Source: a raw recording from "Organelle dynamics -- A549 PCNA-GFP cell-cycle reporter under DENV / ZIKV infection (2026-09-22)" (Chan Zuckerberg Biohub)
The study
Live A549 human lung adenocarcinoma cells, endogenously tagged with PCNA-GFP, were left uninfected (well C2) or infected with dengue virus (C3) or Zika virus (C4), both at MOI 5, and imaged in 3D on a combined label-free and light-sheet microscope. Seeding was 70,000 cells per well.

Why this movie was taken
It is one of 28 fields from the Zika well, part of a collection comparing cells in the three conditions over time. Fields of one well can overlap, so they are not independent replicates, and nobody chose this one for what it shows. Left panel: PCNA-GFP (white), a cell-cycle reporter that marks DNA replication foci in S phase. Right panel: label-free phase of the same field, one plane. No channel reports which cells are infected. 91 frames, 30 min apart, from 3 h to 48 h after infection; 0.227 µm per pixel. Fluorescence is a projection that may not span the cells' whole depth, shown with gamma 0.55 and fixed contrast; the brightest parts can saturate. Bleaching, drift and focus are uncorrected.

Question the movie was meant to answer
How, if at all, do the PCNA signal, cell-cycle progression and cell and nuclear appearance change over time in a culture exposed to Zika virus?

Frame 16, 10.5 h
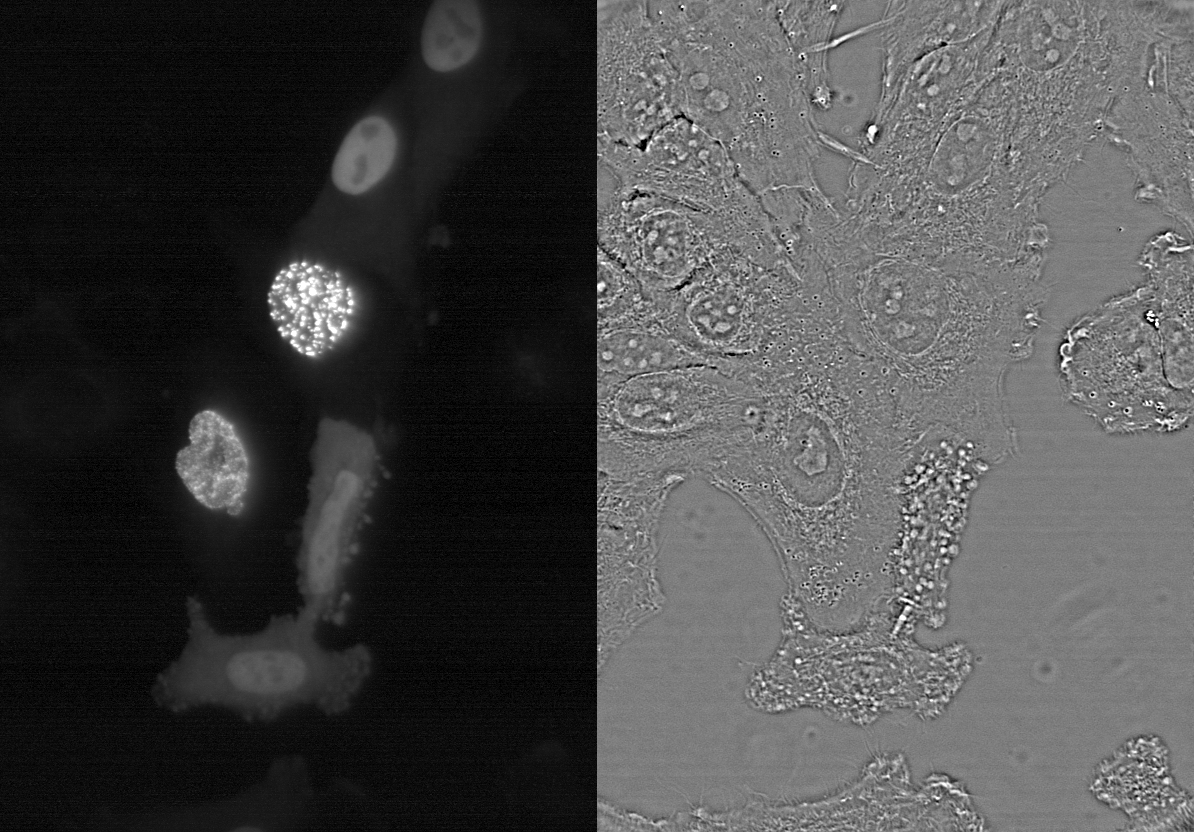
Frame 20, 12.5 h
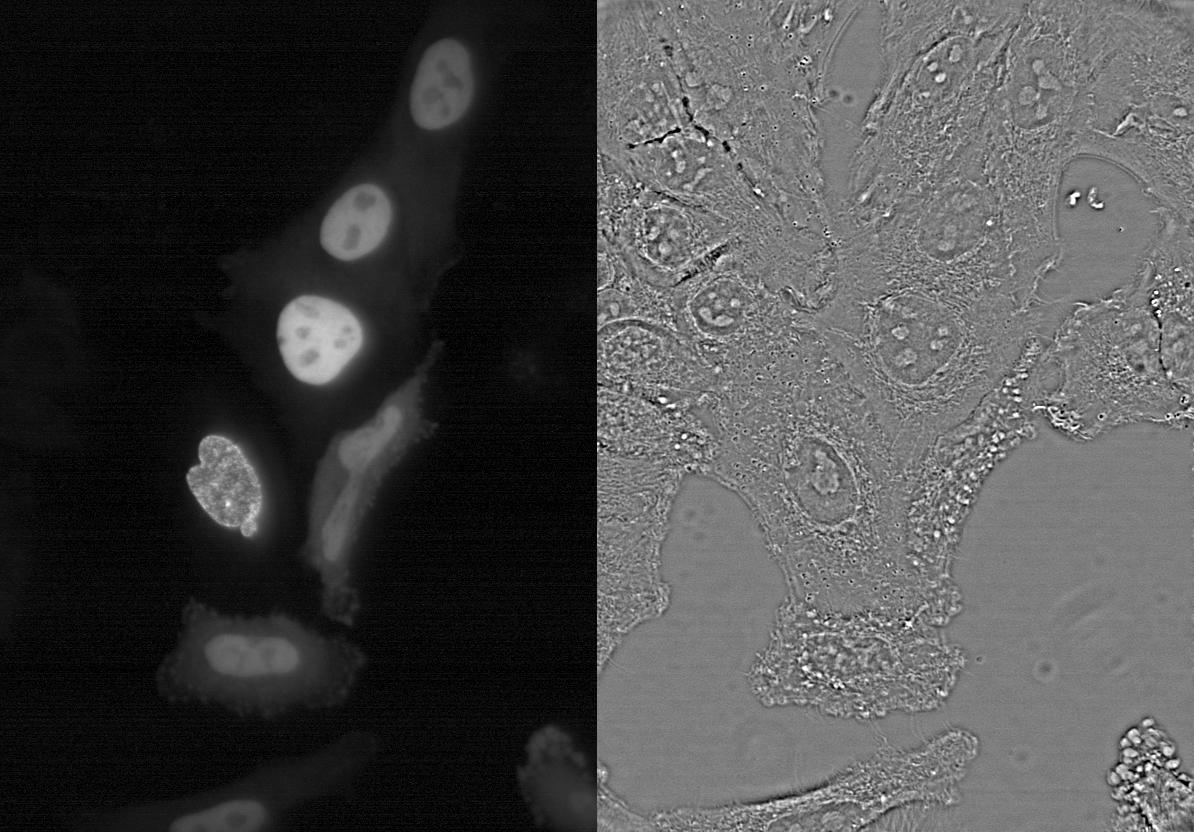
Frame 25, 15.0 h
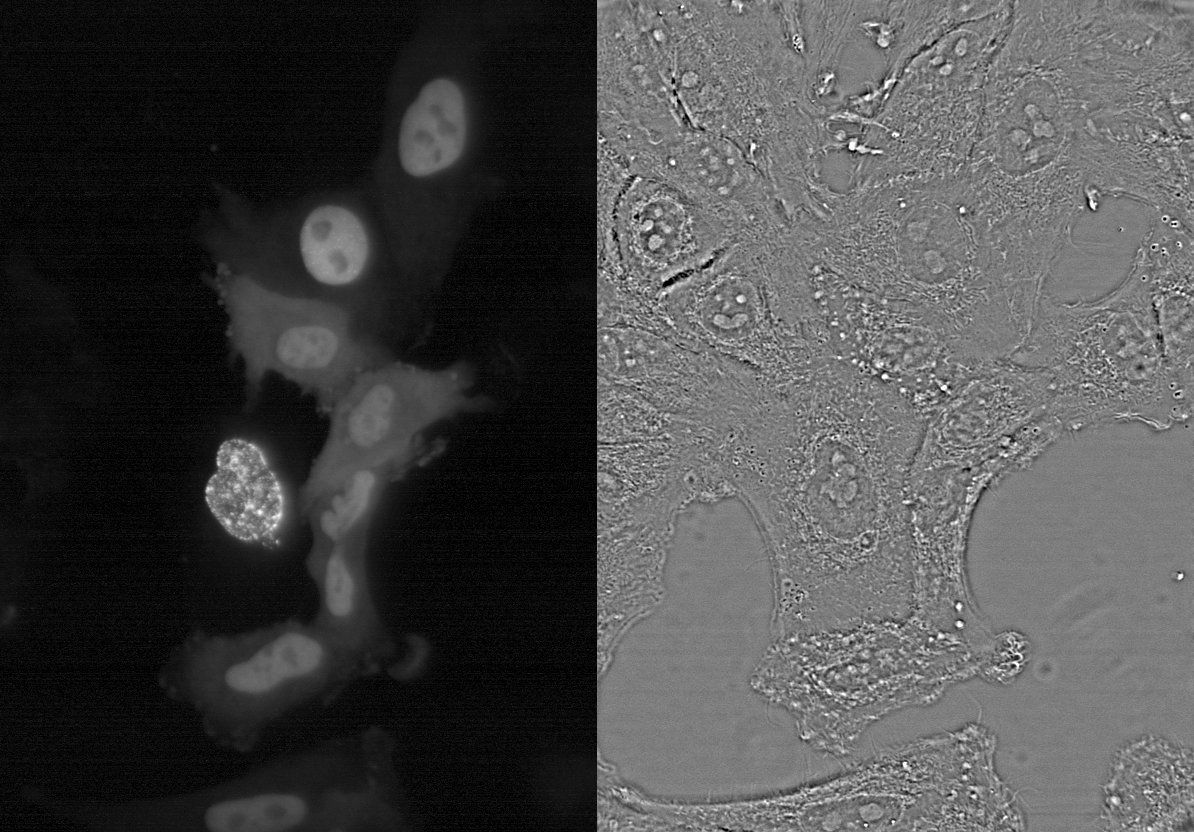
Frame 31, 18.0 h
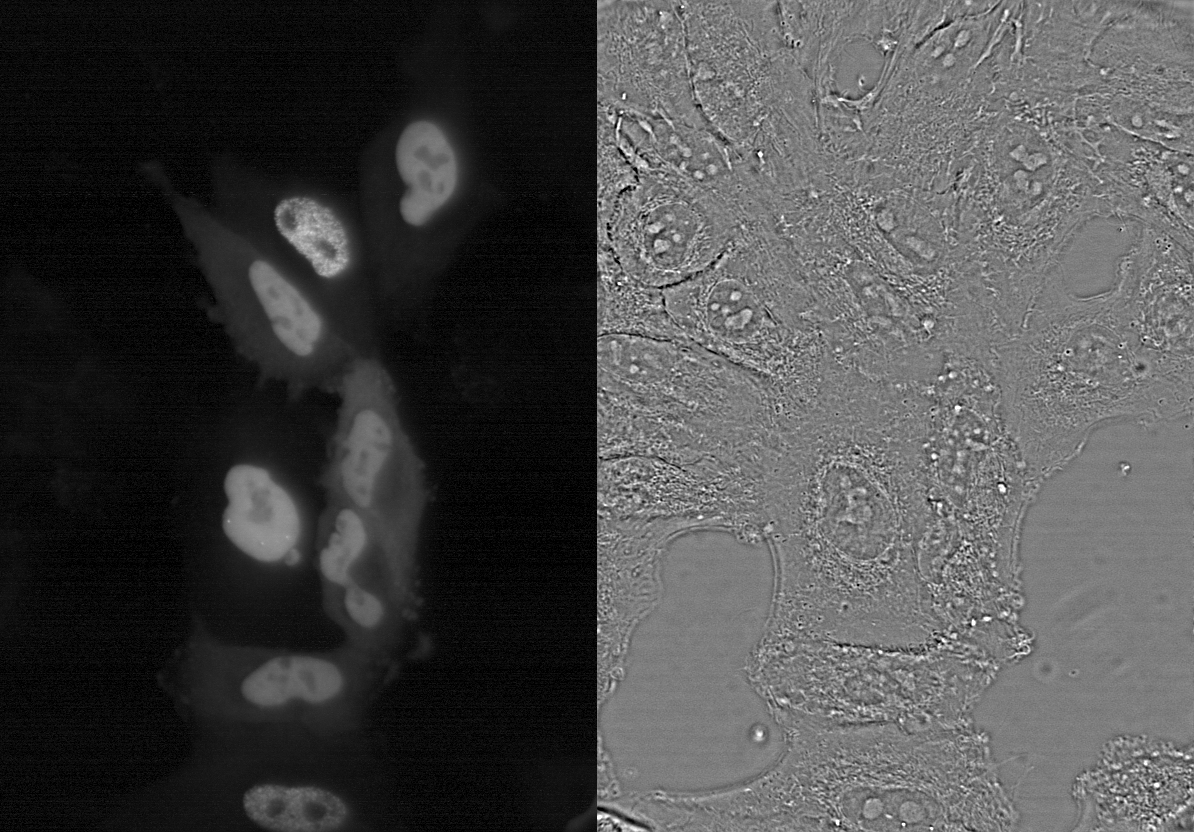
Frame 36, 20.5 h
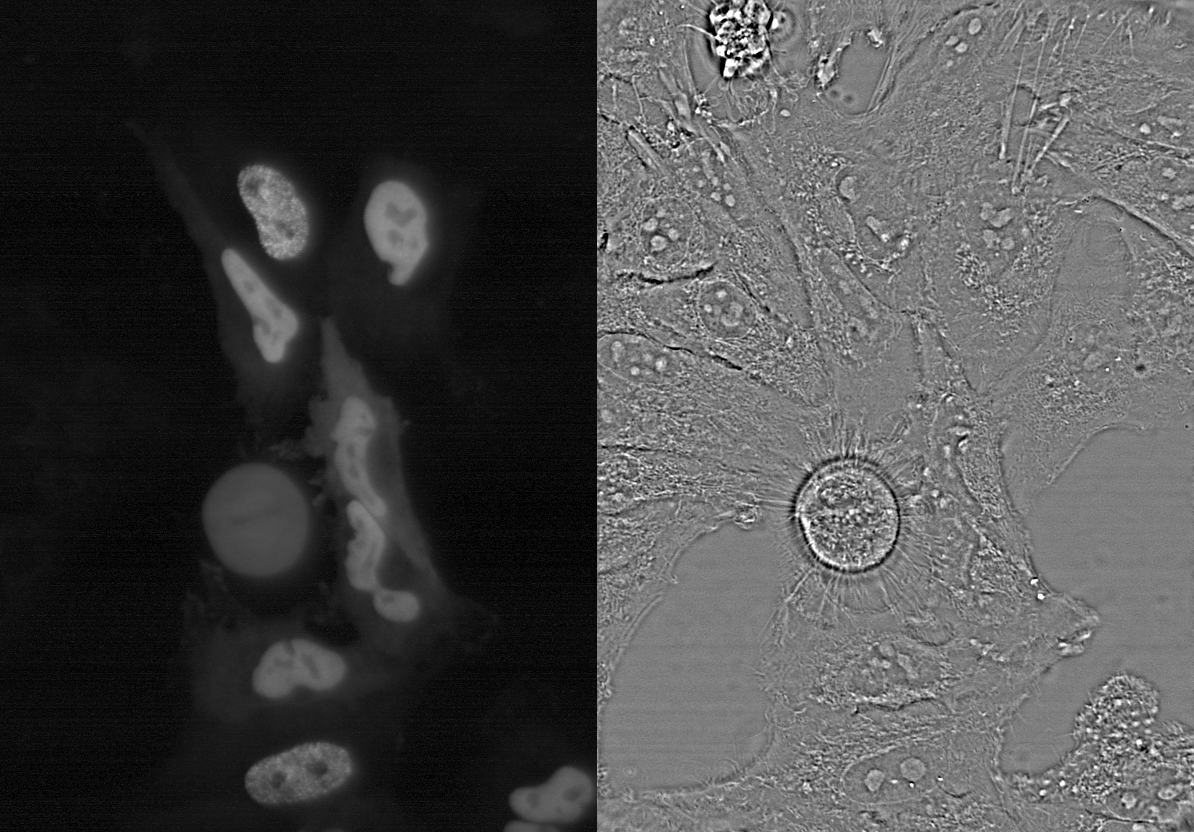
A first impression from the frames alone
No daughter of the three central cells restarts replication. Seen: all six keep smooth PCNA for 15 to 33 h after birth, while cells already in S largely complete it and three other cells enter S at 15.0-22.5 h. The two uninfected daughters measured entered S about 8 h after mitosis. Inference: the G1-to-S decision after a division in exposed culture may be blocked by interferon, ER stress, or inherited replication damage, while ongoing S phase continues.

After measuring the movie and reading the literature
Zika-exposed daughter cells stop copying DNA
In one well of lung cancer cells exposed to Zika virus, 0 of 12 followed daughters born 10-21 hours after infection began copying DNA, against 11 of 12 in one uninfected well, but whether the virus caused this is untested.

What could not be tested comes first: nothing marks infected cells, each condition is one well, dengue was not opened, scoring was not blind, and no p21, phospho-Rb or interferon readout exists. Cause and mechanism are therefore untested.

What is seen: three central cells in S phase early on finished it, passed through a smooth G2 and divided at 9.5, 14.0 and 20.5 h. 0 of their 6 daughters showed foci again in 15 to about 34 h of follow-up. Texture medians were 0.054-0.069 in daughters against 0.10-0.16 in S cells. Single frames overlap: daughters reach 0.090 while some S cells dip to 0.075. B1 was measured in 45 of 67 frames. Persistence and the images carry the call.

The comparison: in the same birth window (frames 14-37), 0 of 12 daughters in three Zika fields entered S in 14-36.5 h, and 11 of 12 in three uninfected fields entered in 6-11.5 h (mother-level exact p = 0.001; main movie alone p = 0.012). The window was picked after looking, and control births in it end somewhat earlier than the latest Zika births.

Against a simple block: six of 14 evaluable later-born control daughters stayed smooth for 16-17 h, so long smoothness alone does not mark infection. Three early-born cells in Zika field 0024 entered S late, and one divided again; four cells in 0113 already born at the start also entered. Of three later S entrants in the main movie, one finished and two died.

Could processing produce it? The projection may miss part of a nucleus, and gamma and compression soften faint foci. Neighbours in the same frames, and dim lobed control nuclei, show foci clearly, so this is unlikely to explain nuclei smooth over 30-68 consecutive frames. No frames were averaged or skipped in texture measurement; many lineage sheets used every second frame, which adds about 0.5 h of error.

The reading kept is narrow: in this well, daughters born some hours into exposure stop or stall before S while committed cells proceed. The nearest paper opened reports the same pattern after glucose withdrawal, through inherited p21. Zika-infected progenitors show p53 and CDKN1A activation, yet another progenitor study finds G1/S checkpoints not activated. What remains new is per-daughter timing in a Zika-exposed culture, not found in limited searches. Next: all 84 fields scored blind, replicate wells, and antigen with p21 and phospho-Rb staining.

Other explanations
1. Well difference unrelated to virus (density, handling, light): about 20%, not excluded; one well per condition. Against: the Zika well shows S completion and mitosis before the failure.

2. Ordinary long G1 or crowding: about 10%. For: six control daughters stayed smooth 16-17 h, three in 0189 (born frames 57-59) and three in 0064 (born about frame 57). This partly meets the reader's refuting condition. Against: 11 of 12 controls born in the matched window entered.

3. Dying cells that could not enter: contributory. B2 and A2 died and A1 was lost or dying in the main movie; a daughter in 0113 also died. Against: five of the main six were followed at least 27 h, beyond the longest control entry time seen, 13.5 h.

4. Missed foci: under 5%. See details: texture overlaps in single frames, but persistent smoothness beside neighbours with foci argues against it.

5. Post-mitotic stop after faulty division: A2, B2 and C2 have lobed or fragmented nuclei. Lobed control daughters still entered S, so lobing alone does not suffice.

6. Infected versus bystander cells: cannot be told apart.

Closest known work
Nearest opened: PMC10359942 (keyword passages). Glucose withdrawal lets cells finish their current cycle, but daughters of cells starved from G1 mostly become quiescent through p21 inherited from the mother. Same pattern; differs in stimulus (no virus) and has a tested mechanism. There, mothers stressed from S give daughters an equal choice; here the three main mothers were in S early in the film and 0 of 6 daughters entered.

PMC5133962 (opened to keyword passages): Zika in human neural progenitors: p53 activation, raised CDKN1A, cell-cycle arrest discussed. Same virus; other cell type, population data.

PMC9093132 (opened to keyword passages): Zika in neural progenitors: neither G1/S nor G2/M damage checkpoint activated, unscheduled mitosis. Goes against a damage-checkpoint route, in another cell type.

PMC7349056 (opened to keyword passages): RIG-I senses Zika in A549 and drives interferon; passages seen concern apoptosis.

Not opened, abstracts only: PMC5364389 (mother S-phase damage, p21 and daughter G1), PMC11876327 (p21 quiescence in lung cancer lines), PMC8265652 (Zika unfolded protein response in A549), PMC5464964 (endogenous PCNA reporter).

Left as new: only per-daughter mitosis-to-S times in a Zika-exposed culture, not found in these limited searches.

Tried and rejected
Fully automatic tracking broke at mitosis and touching nuclei; lineages and entry frames were read by eye to about +/-0.5-1 h, unblinded, with texture as support. One counted control entry (0189 track 47, frame 53) never crossed the texture line for three frames on its own track and was read by eye.

Automatic crossings in Zika not counted as entry: 0113 tracks 25 and 15 (small lobe; neighbouring corpse) and 0024 track 42 (death). Counting them would weaken the result; the images do not show S foci.

In the all-births run 0024 tracks 42 and 35 were grouped as sisters, but the images show 42 and 2 are the sisters; its permutation p-values are therefore not used. The 0024 late entrants were given a birth at frame 3, which was not seen directly. A check is unaffected by either.

Left out: the main movie's upper-right cell, smooth with no S from frame 1 to about 84, birth unseen and G1 or G2 unknown; and a bottom-edge cell speckled at frames 60-78, birth unseen, which shows foci can be present after 30 h.

